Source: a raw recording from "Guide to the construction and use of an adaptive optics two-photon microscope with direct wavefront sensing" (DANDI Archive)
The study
Tissue distorts excitation light, so two-photon images blur with depth. The authors describe a microscope that measures the distortion from a guide star of dye in the blood and corrects it with adaptive optics. The collection holds demonstration recordings in mouse barrel cortex, which processes whisker touch, made to ask whether the activity of single neurons and synapses can be resolved in deep layers.

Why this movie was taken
It is a demonstration in layer 5 of a living male Rbp4-Cre mouse, 60 days old. Rbp4-positive pyramidal neurons, with cell bodies and dendrites in view, carry the red calcium indicator jRGECO1a (grey; brighter when a neuron fires), excited at 1030 nm. One panel, about 150 µm wide (0.4 µm pixels). Imaging was at 5.55 frames/s; two raw frames are averaged per movie frame (about 0.36 s). The clip is 59.46 s (166 frames) from within a longer recording, with light smoothing, fixed contrast and motion-correction borders cropped. No stimulus or behaviour is recorded; wakefulness and exact depth are not given. The clip was not chosen for its content and may be uneventful.

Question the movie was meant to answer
Can fluorescence changes be resolved in individual layer 5 cell bodies and dendrites, and if so, in which ones and when?

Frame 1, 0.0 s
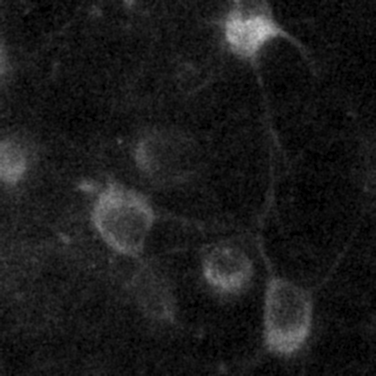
Layer 5 pyramidal neurons gather input on basal dendrites in their own layer and on an apical dendrite that climbs toward the cortical surface; the soma integrates it, and the axon carries the resulting spikes to other cortical areas or subcortical targets. Each spike opens voltage-gated calcium channels, and jRGECO1a brightens as its calmodulin domain binds the incoming calcium. From other work, its signal rises within tens of milliseconds and decays over hundreds, so at 0.36 s per frame a burst should appear as a quick rise and slower fall, without single spikes being separated. The recording asks which somata and dendrites show such transients, here probably during spontaneous activity.

At the start, about half a dozen somata lie in or near focus. Several hold the sensor in a cytoplasmic ring around a darker nucleus, as expected for a nuclear-excluded indicator in cells that look healthy. The brightest soma shows no clear nucleus and gives rise to thin processes, probably dendrites, one curving toward the elongated soma across the field. Its brightness could mean raised calcium, higher sensor expression or a section through cytoplasm. Dimmer cells may be slightly out of focus or weakly expressing. One frame cannot identify who is firing; it provides only the baseline.

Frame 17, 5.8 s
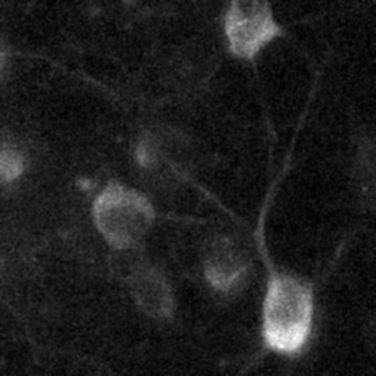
The elongated neuron fires, most likely building up to a burst of several spikes. Its soma stays at baseline through 4.3 s, steps up at 4.7 s, climbs slowly through 5.4 s and then jumps at 5.8 s to about three times its resting signal, and a stem dendrite lights up with it, along with the two branches beyond its fork. Back-propagating spikes opening calcium channels along the dendrites would explain this shared rise, though the sampling cannot show whether soma or dendrite led. No other soma shows a comparable rise at 5.8 s.

A small shift in focus also occurred at 4.7 s: the round neighbour shrinks to a crescent and the uppermost soma's nucleus begins to show. It coincides with the elongated soma's first small step, which could therefore be partly focal, but not with the jump a second later.

The uppermost neuron was probably active earlier. Its soma nearly doubles between 1.1 and 2.2 s without a change of outline, and rises again near 4.0 s, each time with its descending and curved processes, so calcium is a better reading than focus. Its later drop at 4.7 s is mixed with the focal shift.

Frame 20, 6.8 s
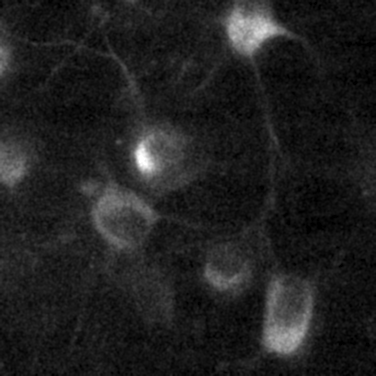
A second layer 5 neuron probably fires as the elongated one recovers. The small central soma, dim through 6.1 s, brightens at 6.5 s and becomes the brightest cell by 6.8 s, at more than three times its earlier signal and most intensely in a cytoplasmic crescent beside its nucleus. A rise over two frames suggests calcium building up over several spikes. A branching process leading up to this soma also appears, probably its dendrite invaded by back-propagating spikes.

The elongated soma meanwhile dims stepwise from 5.8 s, as expected when spiking stops, calcium is pumped out or sequestered, and the sensor releases it. The two cells thus peak about a second apart rather than together.

The uppermost neuron probably becomes active too: its soma nearly doubles between 6.1 and 6.8 s while its descending, curved and short processes brighten with it. The focal plane also moved, since the oval soma blurs and the uppermost soma loses its visible nucleus. That could contribute to the uppermost cell's rise, to the fading of the elongated cell's stem and to part of the new dendrite's appearance, but less easily to the central soma's large rise.

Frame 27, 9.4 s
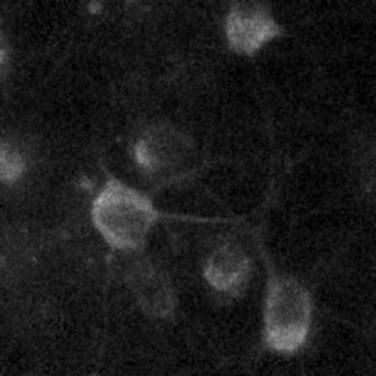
The central neuron recovers, the elongated neuron fires again, and the oval neuron probably begins its own event. The central soma stays bright through 7.2 s, then declines over about two seconds, halving in a little over one. Its branched dendrite fades sooner, mostly by 7.6 to 7.9 s, probably because a thin process has more membrane per volume and clears calcium faster.

The elongated soma, stem and branches brighten together at 7.2 s, then fade by 9.0 s, supporting a second burst with back-propagating spikes. The uppermost soma peaks in the same frame, with its descending process at its brightest so far, and then dims smoothly for about two seconds. That rise and decay favours a real transient in this cell, so the two neurons were probably active together.

At 9.4 s the oval soma brightens along with the straight process leaving it, while the other somata do not rise. This favours firing, although its less distinct nucleus suggests a focal shift may contribute. The process may therefore belong to the oval cell, rather than being a branch of the elongated cell, or the two may overlap.

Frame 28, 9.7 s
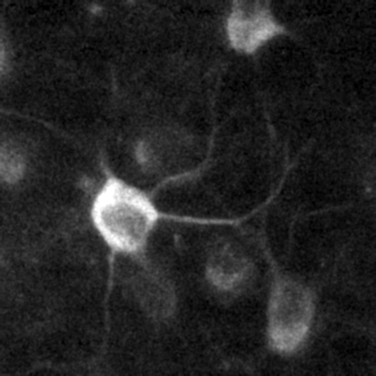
The oval neuron fires hard, probably a high-frequency burst, confirming the event suspected at 9.4 s. Its cytoplasmic ring jumps to the brightest signal in the field within one frame. The nuclear region stays about half as bright as the ring, as expected for a largely nuclear-excluded sensor, although it brightens in the same frame, probably because cytoplasm above and below it is included. Dendrites leaving several sides of the soma light up together, including the straight process, its curved continuation and the winding process beside it. Back-propagating spikes opening calcium channels throughout the arbor would explain this. These are probably mostly basal dendrites lying in the imaging plane; the thin process below could be a dendrite or the axon.

Most neighbouring somata stay level or dim, but the uppermost soma rises by about half in the same frame, and the faint signal between the cells rises across the whole field. So the oval cell's burst probably rides on wider local activity. The uppermost soma's nucleus also becomes clearer, so a focal shift may add to that cell's rise, but it cannot account for the oval soma's jump.

The straight process now clearly belongs to the oval cell; its distal branches run close to the elongated cell's own dendrite, so earlier branch assignments there are uncertain.

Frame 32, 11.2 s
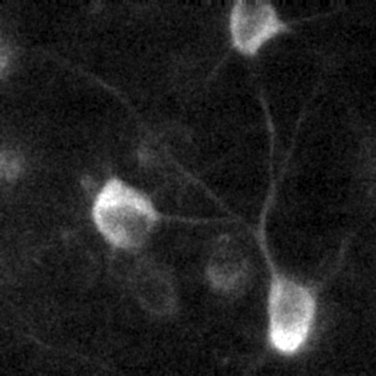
The elongated neuron fires again, probably a strong burst, while the oval neuron recovers. The elongated soma rises only slightly by 10.8 s, then jumps by 11.2 s to the brightest signal in the field. Its stem dendrite lights up in the same frame, with one climbing branch and a diagonal branch running back past the oval cell, as expected if back-propagating spikes invade the arbor.

The uppermost neuron probably fires alongside it. Its soma nearly doubles between 10.8 and 11.2 s, and its long descending process and a short process light up with it. The descending process meets the elongated cell's stem from above, so the two trees look joined there although they lead to different somata. The uppermost soma's nucleus sharpens too, so a focal shift may contribute, but the rise is large and shared with its processes.

The oval soma is still well above rest at 11.2 s, having lost less than half of its rise since 10.1 s, whereas most of its dendrites are nearly gone by 10.8 s, again consistent with faster calcium clearance in thin processes. The straight process remains faintly visible. The other somata stay flat, arguing against a field-wide event.

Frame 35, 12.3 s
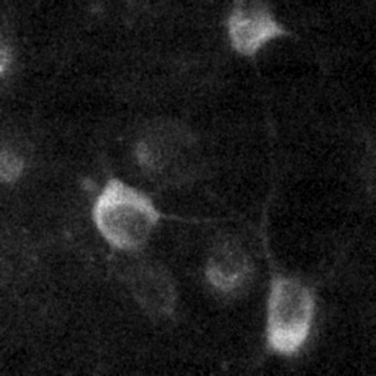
The elongated neuron recovers from its burst, and no other cell visibly starts a new one. Its soma dims stepwise from 11.2 to 12.3 s, halving in just under a second, but keeps a bright mass of cytoplasm at the end opposite the stem, so the event has not fully decayed. The dendrites fade sooner: the diagonal branch is nearly lost by 11.5 s, the climbing branch by 11.9 s, and only a faint stem remains at 12.3 s. That order, thinnest first, fits faster calcium clearance where membrane is large relative to volume, although thin branches also sink into noise sooner and slight defocus could contribute.

The oval cell's straight process stays visible while the elongated cell's tree fades, supporting their separation. It is still somewhat brighter than before the oval burst and keeps dimming, so residual calcium probably adds to resting sensor fluorescence there.

The uppermost soma is brightest at 11.5 s and then dims smoothly, with its descending process fading by 11.9 s. Its nucleus becomes less distinct, so focus changes as well, but a one-frame build-up followed by decay, dendrite before soma, supports real firing from 11.2 s.

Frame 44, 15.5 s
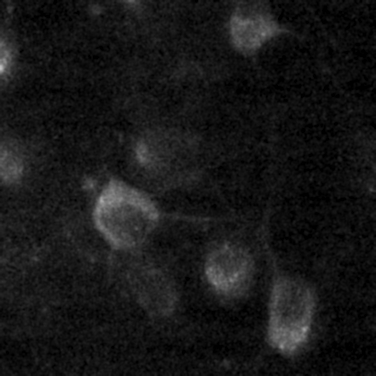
The layer 5 neurons go quiet: for about three seconds no soma shows a sharp rise and no dendritic tree lights up. The elongated, oval and uppermost somata dim gradually, most clearly the cytoplasm at the elongated cell's far end. Calcium is probably still being pumped out or sequestered after the earlier bursts, with little new firing to replace it. The left-edge somata do not dim alike, arguing against a field-wide loss of signal.

The oval soma approaches its resting level only near 15 s, about five seconds after its burst, a slow tail that may come from a large calcium load, slow sensor release or sparse spiking. Its straight process is also back near its pre-burst level but remains visible, favouring resting fluorescence there, while the elongated cell's stem becomes barely visible.

The round soma between these two cells brightens slightly and its ring fills out. Without an abrupt onset or a lit dendrite, a small focal shift is as likely as weak firing.

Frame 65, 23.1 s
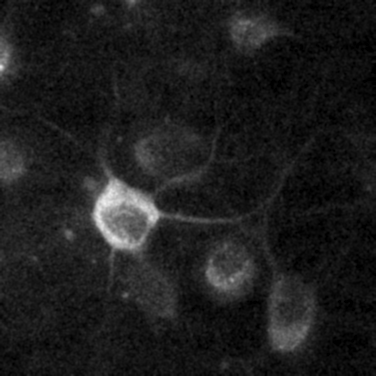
The oval neuron ends the quiet spell and fires in repeated episodes, probably short bursts. Its cytoplasmic ring rises at 16.6 to 16.9 s, falls back by 19.5 s, brightens more strongly in one frame at 20.5 s, partly recovers by 21.6 s, and is brightest at 23.1 s. The second rise is larger than the first, which could mean more spikes; the third is about the same size as the second but starts before calcium has cleared, so its higher peak reflects summation as well.

The straight, winding, upper and lower processes strengthen and fade with the soma, as repeated invasion by back-propagating spikes would produce. The curved continuation of the straight process lights up past the elongated cell's stem while the elongated soma stays dim, so it probably belongs to the oval cell.

The uppermost neuron fires too, one frame after the oval cell's first rise: its soma doubles at 16.9 s, its descending process lights up, and both fade over the next second or two without a matching change of outline. It stays silent during the oval cell's later bursts, and the elongated and round somata do not rise.

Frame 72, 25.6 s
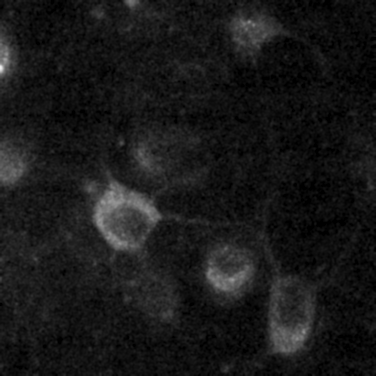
The oval neuron stops its run of bursts and recovers, with no new rise in its soma and no clear firing elsewhere. Its cytoplasmic ring dims steadily from 23.1 to 25.6 s but stays among the brighter somata, as expected if pumps and internal stores are still clearing the calcium left by several closely spaced bursts.

Its dendrites empty sooner: the curved continuation and the far part of the winding process are largely lost by 23.4 to 23.8 s, while the soma is still bright. Distal branches thus again fade before the soma, probably through faster clearance, though they also reach the noise sooner.

A focal shift contributes late: the round soma's ring sharpens into a crescent and stays brighter without decaying, and the uppermost cell's curved process and the elongated cell's stem become easier to see without their somata jumping. The straight process is now only faint, close to its resting level.

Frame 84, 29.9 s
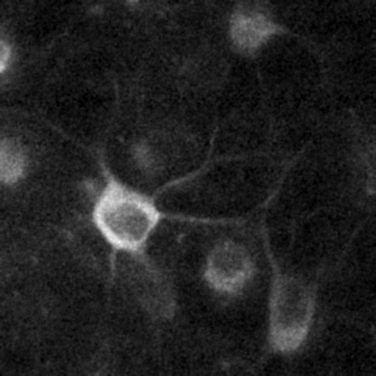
Three layer 5 neurons appear to fire in turn. The lower left-edge soma goes first, doubling at 27.4 s, reaching about three times its earlier signal at 27.7 s and then dimming over about two seconds, consistent with a burst followed by calcium clearance. A long dendrite at the top rises and peaks in the same two frames without a visible parent soma, so it may belong to that cell or to one outside the plane. A segment close to the oval cell's winding process also lights while the oval soma keeps dimming, which suggests another cell's dendrite or, less likely, a local dendritic calcium event.

At 28.5 s the uppermost soma brightens with its curved process and its long descending one, good evidence that it fires. The descending process meets the elongated cell's stem, but that soma does not rise then, so part of the stem's signal may be overlap.

The oval neuron then fires hard, near baseline at 29.2 s and bright by 29.9 s. Its straight, winding, upper and lower dendrites light together, as back-propagating spikes would produce. The faint signal between cells already rises across the field at 29.5 s, one frame before the soma's jump, so wider local activity probably preceded the burst.

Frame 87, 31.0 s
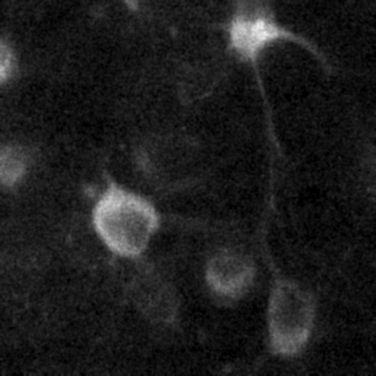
The uppermost neuron probably fires next, while the oval neuron recovers from its burst. The uppermost soma changes little through 30.3 s, then doubles by 30.6 s and stays bright at 31.0 s, along with its curved process and the long descending one. Back-propagating spikes raising calcium in both dendrites would explain this. The descending process forks above the elongated cell's stem, and one strand runs down toward that stem while the elongated soma stays level, so the signal there is again probably overlap rather than that cell firing.

The oval soma brightens a little further to a peak at 30.3 s, then loses about half of its rise by 31.0 s, while its winding dendrite is faint by 30.6 s and its straight process is nearly lost by 31.0 s. Faster dendritic clearance fits, yet the winding process also broadens as it fades, the somatic outlines change and the tissue shifts by about 1 µm from 30.6 s, so the focal plane has moved. That shift probably sharpens the uppermost cell's dendrites and hastens the apparent loss of the oval cell's, making their calcium timing less certain.

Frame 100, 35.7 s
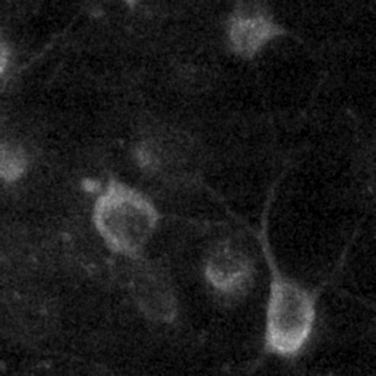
The elongated neuron fires again at the end of this interval, while the uppermost and oval neurons recover. Its soma stays near baseline through 35.3 s, then doubles by 35.7 s together with its stem, the climbing and diagonal branches beyond the fork, and fainter processes from the soma's other shoulder. Back-propagating spikes entering several dendrites would explain this. With the uppermost soma dim, the stem signal is now clearly the elongated cell's own, not overlap.

The uppermost soma peaks at 31.4 s and fades over several seconds, whereas its descending process is mostly lost by 32.4 s, again consistent with faster dendritic clearance. The oval soma dims too, but its straight process sharpens at 31.7 to 32.4 s, so its near-loss at 31.0 s was largely focal.

Dendrites without an identifiable parent soma appear briefly: a curved one crossing the uppermost cell's descending process at 33.9 to 34.2 s, and one near the upper left soma at 32.4 and 35.7 s. They may report out-of-plane neurons firing, or focal shifts. The small spot brightening beside the oval soma is equally ambiguous.

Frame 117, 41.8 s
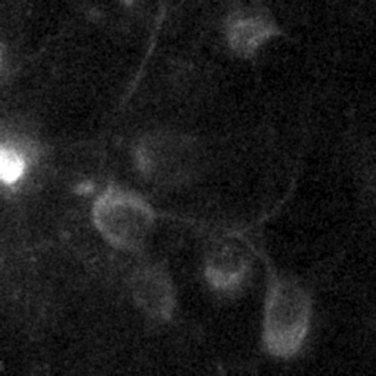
The lower left-edge neuron fires hard at the end of this interval, probably a strong burst. It first brightens weakly, rising by about a third at 37.1 s, staying up to 38.2 s and sinking back over two to three seconds, which could be sparse firing, although the first step comes with a brief tissue shift. By 41.8 s it then jumps in one frame to outshine every other cell and saturate the display, so its peak calcium is underestimated. A long dendrite at the top lights up too, repeating the pairing at 27.7 s. That makes it more likely that this dendrite belongs to the left-edge cell or to a co-active, out-of-plane neuron, though no connection is visible and the dendrite did not visibly light during the weak rise.

Before this, the elongated neuron peaks at 36.0 s, with its stem and branches brightest in that frame, and then recovers: its soma loses half of its rise in about 0.6 s, its branches go first, and its shoulder processes are nearly lost by 37.8 s.

At 41.8 s the oval cell's straight process sharpens into a fork, one branch curving upward and the other running down to the elongated stem. Neither soma rises, so a focal shift is more likely than firing, and who owns the lower branch remains uncertain.

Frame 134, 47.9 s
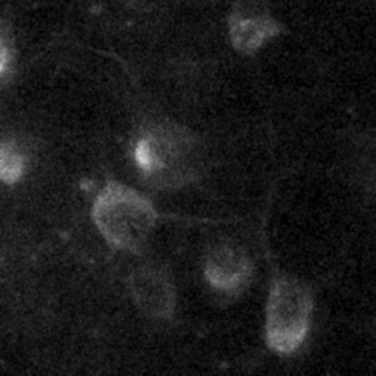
Several layer 5 neurons become active in close succession. The faint signal between cells steps up across the field at 44.3 s, then somata follow about a frame apart: the upper left-edge cell with a nearby forked dendrite at 44.7 s, the central cell from 45.0 s, the uppermost cell modestly at 45.4 s with part of its descending process, and the lower left-edge cell, still recovering from its strong burst, in a new rise at 45.8 s. Shared input to this patch would explain such a cluster, though focus also changes and could exaggerate the weaker rises.

The central neuron responds most clearly, for the first time since its burst near 7 s and probably in bouts. Its crescent of cytoplasm brightens by 45.8 s, partly falls back at 46.8 s, then peaks at 47.9 s. A thin process leading toward it is clear at both peaks and weaker between them, as repeated invasion by back-propagating spikes would produce. The elongated soma and stem brighten slightly at 46.5 to 47.2 s, perhaps weak firing.

The long dendrite paired with the lower left-edge cell is nearly gone by 42.9 s, sooner than the soma, and does not visibly relight at 45.8 s. The climbing process runs directly into the elongated soma at 42.9 to 44.0 s and so is that cell's stem; the lower branch questioned at 41.8 s stays unassigned.

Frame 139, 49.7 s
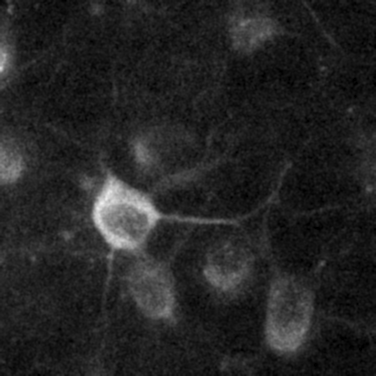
The oval neuron fires hard again, probably a burst, and the soma just below it fires at nearly the same time, while the central neuron recovers. The oval soma stays near baseline through 49.0 s, rises slightly at 49.4 s, then jumps by 49.7 s. The straight dendrite and its upward-curving continuation strengthen in the same frame, along with the upper and lower processes, as expected if back-propagating spikes invade the arbor. The elongated soma stays level, again supporting the oval cell's ownership of that continuation.

The soma below, normally among the dimmest, nearly doubles at 49.4 s and reaches more than two and a half times its earlier signal at 49.7 s. A focal shift may add to this, since the uppermost soma's nucleus blurs, but the size of the rise favours firing. The faint signal between cells also jumps across the whole field at 49.4 s, before the oval soma's main rise, and stray dendrites light at 49.7 s; the tracked neighbours stay level, so this looks like a shared network event that recruits only some somata. In other cortex, such diffuse signal reflects many axons and dendrites together (PMC5519560).

The broad winding process also appears at 49.4 s and barely strengthens with the oval soma, so defocus or another owner is possible. The central soma dims from 47.9 s, consistent with calcium clearance.

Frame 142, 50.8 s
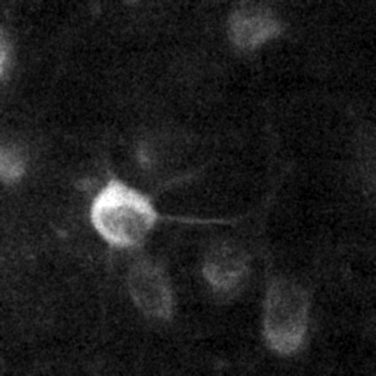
The oval neuron's burst continues past 49.7 s, then recovery begins. Its cytoplasm peaks at 50.1 s, saturating the display above the nucleus, so peak calcium is underestimated. The upper, lower, straight and winding dendrites strengthen together out to distal branches, as expected if back-propagating spikes invade much of the arbor. No other soma rises now. The soma below is already dimming from 49.7 s, its ring and darker nucleus plainly visible at 50.1 s; that orderly fall, with the cell still in focus, supports real firing rather than a change of depth. The diffuse signal across the field falls back over the same second.

The winding process now narrows to meet the oval soma, and its climbing continuation lights with it, favouring this cell's ownership over the doubt raised at 49.7 s. The straight dendrite also forks, and its lower branch brightens while the elongated soma stays level, so that branch may be the oval cell's, passing near the elongated cell's separate stem.

By 50.8 s the soma has dimmed only partly, while most distal branches are nearly lost. Faster dendritic clearance fits, but the abrupt loss of the lower process at 50.5 s, as the soma beneath blurs, suggests a focal shift contributes.

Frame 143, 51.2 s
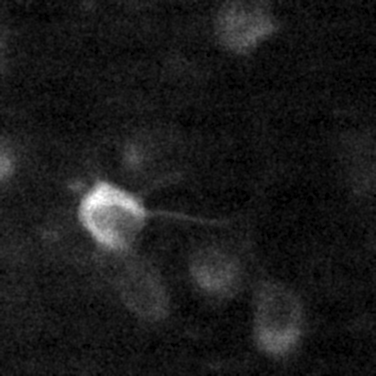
The oval neuron is probably still clearing calcium from its burst, but the tissue moves as it does so, and no layer 5 neuron clearly starts a new event. The whole group of somata shifts sideways by roughly 4 µm, carrying the upper left-edge cell almost out of view, so that cell's loss is not a calcium decline. The brain probably moved within the skull, perhaps as the animal moved, although no behaviour was recorded.

The depth changes too: the round soma's crescent fills into a blurred disc, the elongated soma's nucleus becomes clearer, and the oval cell's cytoplasmic ring opens on its lower side. The oval soma's modest dimming therefore mixes recovery with a different section through the cell. Its straight dendrite stays connected but is fainter and appears bent, probably because the tissue moved during the scan. The faint climbing process beyond it is nearly lost, which cannot be assigned to calcium clearance alone.

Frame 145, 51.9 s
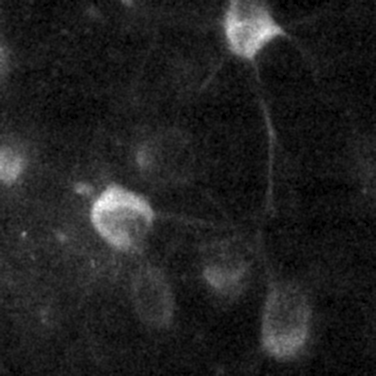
The uppermost neuron fires, and the lower left-edge neuron probably begins to, as the tissue returns toward its earlier position. The uppermost soma, dim at 51.2 s, brightens slightly by 51.5 s and to about three times that level by 51.9 s. Its long descending process emerges faintly, then strengthens with the soma, and a curved process and a short one on the opposite side also appear. Back-propagating spikes raising calcium across these dendrites would explain this, as at 30.6 s. Refocusing sharpens the soma's outline and may exaggerate the rise, but the round, elongated and central somata do not jump.

The lower left-edge soma is back in view at 51.9 s and is clearly brighter than before the movement, so its rise is not only its return. The faint signal between cells rises too, most near the left-edge and oval cells, already at 51.5 s. The two neurons may share input, perhaps linked to whatever moved the brain, though no behaviour was recorded. A faint strand continues toward the elongated soma, which stays near baseline, so this is probably that cell's resting stem or overlap.

The oval soma stays bright while recovering slowly. Its straight dendrite is still visible at 51.5 s but nearly lost by 51.9 s; with the round soma's crescent returning, changed depth could account for much of that loss.

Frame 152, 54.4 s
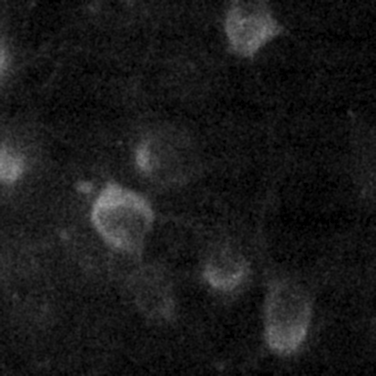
The uppermost and lower left-edge neurons recover from firing together and the oval neuron keeps clearing calcium, with no convincing new burst. The uppermost soma stays bright through 52.3 s, then dims in steps. Its curved and short processes are nearly gone by 52.6 s, and its descending process by 53.3 s. The lower left-edge soma rises further to 52.3 s and then falls back over about a second, a transient of its own beside the uppermost cell's, while the round and elongated somata stay flat. That supports real firing in both cells rather than a change of focus.

The oval soma's decline now spans more than four seconds after its 50.1 s peak, a slow tail like the one after 9.7 s, probably from a large calcium load. Its straight dendrite strengthens at 52.3 to 52.6 s and again at 53.7 s while the soma dims, so its near-loss at 51.9 s was mainly focal. The descending process also faintly reappears at 53.7 s, so focus contributes to its fading too.

The central soma's crescent brightens slowly from 53.3 to 54.4 s. No dendrite clearly lights and the round soma's crescent sharpens as well, so weak firing and a focal shift cannot yet be separated.

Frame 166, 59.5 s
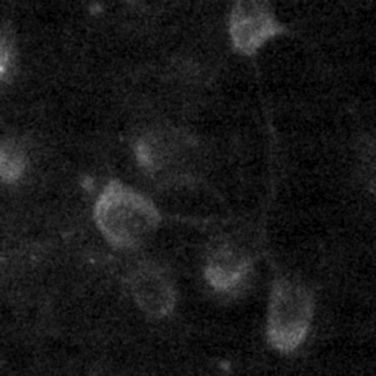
The central neuron fires two bouts, and the uppermost cell may begin an event as the recording ends. The central soma climbs slowly through 55.1 s, doubles in one frame at 55.5 s, partly falls back by 56.2 s, then jumps to a higher peak at 56.9 s and returns near rest by 59.5 s. The dendrite curving toward it lights at 55.5 to 55.9 s, weakens, and lights again at 56.9 s as a fork, then is nearly gone by 57.7 s while the soma is still bright. Each bout thus looks like a burst whose spikes briefly invade the dendrites, with the second adding to calcium left by the first. The slow rise from before 54.4 s may have been sparse firing that preceded them, or partly focus.

The oval soma is near rest. It brightens slightly at 56.9 to 57.3 s as its straight dendrite becomes clearer, too little to separate weak firing from refocusing.

At 59.5 s the uppermost soma brightens modestly and its descending process reappears, reaching the elongated cell's stem while that soma stays level. This could be firing, but the tissue has shifted and the nuclear outlines have changed; without later frames, it stays unresolved.

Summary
Layer 5 pyramidal neurons turn dendritic input into spikes. Spikes that also travel back into the dendrites open calcium channels there, and jRGECO1a reports the calcium. Here brief, bursty events occurred in different cells, often at different moments but sometimes in clusters. The elongated neuron peaked at 5.8 (rising from 4.7), 7.2, 11.2 and 36.0 s. The central neuron fired near 6.8, at 45.0 to 47.9 and at 55.5 and 56.9 s. The oval neuron fired at 9.7 s, in episodes at 16.6, 20.5 and 23.1 s, and strongly at 29.9 and 49.7 to 50.1 s, the last with the soma below it. The uppermost neuron was probably active in the first 12 s (near 2.2, 4.0, 7.2 and 11.2 s), then fired at 16.9, 28.5, 30.6 and 51.9 s. The lower left-edge neuron fired at 27.4 to 27.7, 41.8, 45.8 and probably 51.9 s. Somata usually rose within one or two frames, often with their dendrites, then dimmed over seconds as calcium was probably pumped out or sequestered. The faint signal between cells also rose across the field, most at 9.7, 29.5, 44.3, 49.4 and 51.5 s. The round soma showed no convincing event. Focal shifts recurred, and the tissue moved sideways by about 4 µm at 51.2 s. By 59.5 s most cells were near baseline, with a possible uppermost event unresolved.

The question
Yes for somata, and partly for dendrites. Fluorescence changes were resolved in five individual cell bodies (elongated, central, oval, uppermost, lower left-edge), and the soma below the oval cell makes a probable sixth. Dendritic changes were clear when a soma and its connected processes rose together: the elongated cell with its stem, one climbing and one diagonal branch (5.8, 11.2, 36.0 s), the oval cell with several dendrites (9.7, 29.9, 49.7 s), and the uppermost cell with its long descending process (16.9, 30.6, 51.9 s). The central cell's dendrites are less certain. Depth shifts, crossing branches near the elongated stem and orphan dendrites limit assignment. Single spikes and the order of soma and dendrite cannot be resolved at 0.36 s per frame, strong peaks saturate the display, and no uncorrected comparison shows what adaptive optics contributed.

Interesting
1. Dendrites lost signal before their somata. The oval cell's straight dendrite halved in about 0.4 to 0.6 s after the 9.7 and 50.1 s peaks and its soma in about 1.3 to 1.6 s; the elongated stem halved in about 0.4 s and its soma in 0.9 s after 11.2 s. Larger membrane-to-volume ratio may speed calcium clearance. Confidence is moderate, because noise, focus and somatic saturation all bias the comparison, and the uppermost cell showed little difference after 51.9 s. Faster volumetric imaging with a calcium-insensitive reference dye would test it.

2. The diffuse signal between cells rose field-wide with the oval cell's bursts, and at 29.5 and 49.4 s it rose one frame before the soma's main jump, while several neighbouring somata stayed flat. In other cortex this signal reflects many axons and dendrites together (PMC5519560). The patch may receive shared input that drives only some cells over threshold. I am fairly confident of the coincidence for the oval cell, which exceeds what time-shifted onsets give, and not of the mechanism; the other cells showed no clear link. Longer recordings with behaviour, local field potential and shuffled event times would test it.

3. A long dendrite at the top lit up with the lower left-edge soma's two largest events, 27.7 and 41.8 s, but not visibly with its weaker rises at 37.1, 45.8 and 51.9 s. It could belong to that cell and need strong bursts to be seen, or to a co-active neuron outside the plane. Two coincidences are weak evidence. Tracing the process in a volume stack would settle ownership; if the cells are separate, repeated recordings could test whether they fire together.

